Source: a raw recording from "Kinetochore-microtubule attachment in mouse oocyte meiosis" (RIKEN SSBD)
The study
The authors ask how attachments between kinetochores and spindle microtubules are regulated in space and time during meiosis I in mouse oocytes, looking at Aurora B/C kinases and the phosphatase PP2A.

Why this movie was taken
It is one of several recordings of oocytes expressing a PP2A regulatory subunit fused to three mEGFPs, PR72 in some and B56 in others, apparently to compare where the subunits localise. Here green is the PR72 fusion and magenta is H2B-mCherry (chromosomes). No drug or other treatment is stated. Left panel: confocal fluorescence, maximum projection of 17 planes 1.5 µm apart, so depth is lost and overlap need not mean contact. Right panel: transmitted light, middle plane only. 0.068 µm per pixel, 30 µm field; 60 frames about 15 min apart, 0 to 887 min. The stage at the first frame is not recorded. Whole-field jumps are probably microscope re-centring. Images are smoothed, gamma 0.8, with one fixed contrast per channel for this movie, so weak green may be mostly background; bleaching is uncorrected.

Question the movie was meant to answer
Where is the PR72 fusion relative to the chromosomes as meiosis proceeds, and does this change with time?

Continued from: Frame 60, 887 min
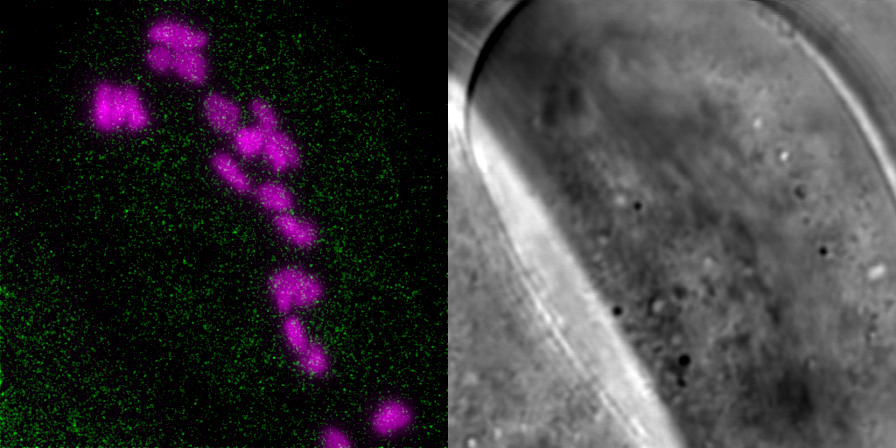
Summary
The oocyte leaves prophase arrest when its germinal vesicle breaks down between 30 and 45 min, probably through rising CDK1 activity. It condenses its bivalents and spreads them by 105 min. From 165 min many are stretched along a shared axis, as if spindle microtubules pulled homologues against intact cohesin. Alignment lags: the group shortens along that axis from about 24 µm at 301 min to 18 µm at 346–376 min, and forms a metaphase I-like plate only by 451 min.

Homologues probably separate between 481 and 496 min: H2B in the main group halves in that step and stays near half. The movement itself fell between frames, and view jumps leave some doubt about cell identity, though the halved H2B and a returning oil-droplet-like sphere favour the same oocyte. One set packs together by 511 min, stays compact to 571 min and respreads by 601 min, probably in prometaphase II. A second set, seen clearly from 692 min, lies in a separate cell by 752 min, probably the first polar body. Its chromosomes stay condensed and unsegregated to 887 min, while the egg's final stage is unseen.

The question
PR72 is mainly cytoplasmic throughout, with no detectable enrichment on chromosomes or at kinetochores. Its surroundings change: it is lower over the nuclear region at 0 min, fills that space by 60 min, and becomes depleted among bivalents, by a little over 15% at 180 min and about a quarter from 196 to 286 min, and it stays lower around them through the metaphase I plate. This fits spindle exclusion. It also avoids the compact set at 511 min and forms no foci at 692 or 887 min. Jumps in its brightness at 661 and 857 min last one frame and are probably instrumental.

One B56 recording from the same study gives the contrast: B56 forms clear foci on prometaphase I bivalents, many at their tips, and on late dyads, where the same measure finds none for PR72 in this oocyte. Weak or brief PR72 binding could still be hidden by noise and projection, and there is no kinetochore marker. Expression levels and display contrast differ between movies.

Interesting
1. Bivalents stretch roughly 4.5 hours before they form a plate. Biorientation may precede congression, with equatorial positioning limiting; shared stretch is clear, but its cause is not. Labelled kinetochores and microtubules, with cold-stable attachment assays, could test this.

2. The probable polar body is large, about 24 by at least 29 µm, and keeps its chromosomes condensed for at least three hours. The spindle may have divided too far from the cortex; in other mouse oocytes polar bodies are larger when the spindle fails to migrate after anaphase onset (PMC6168559). M-phase kinase activity may persist there. Confidence is moderate for size and condensation, low for cause. Whole-oocyte imaging of spindle position and a CDK1 activity sensor could test both ideas.

3. The inner set clusters for about an hour, then disperses, and a B56-expressing oocyte does the same, so this is probably a regular step between the divisions. It could reflect a CDK1 dip or microtubule reorganisation. Confidence in clustering is high, in its cause low to moderate. Tubulin and cyclin B imaging, with timed microtubule depolymerisation, could separate these explanations.

4. Three other PR72 oocytes in the study keep undivided metaphase I-like chromosomes to the end, so this one may be the exception. Expression level or light damage could delay anaphase; the movies cannot say. Uninjected and dimly lit controls would.

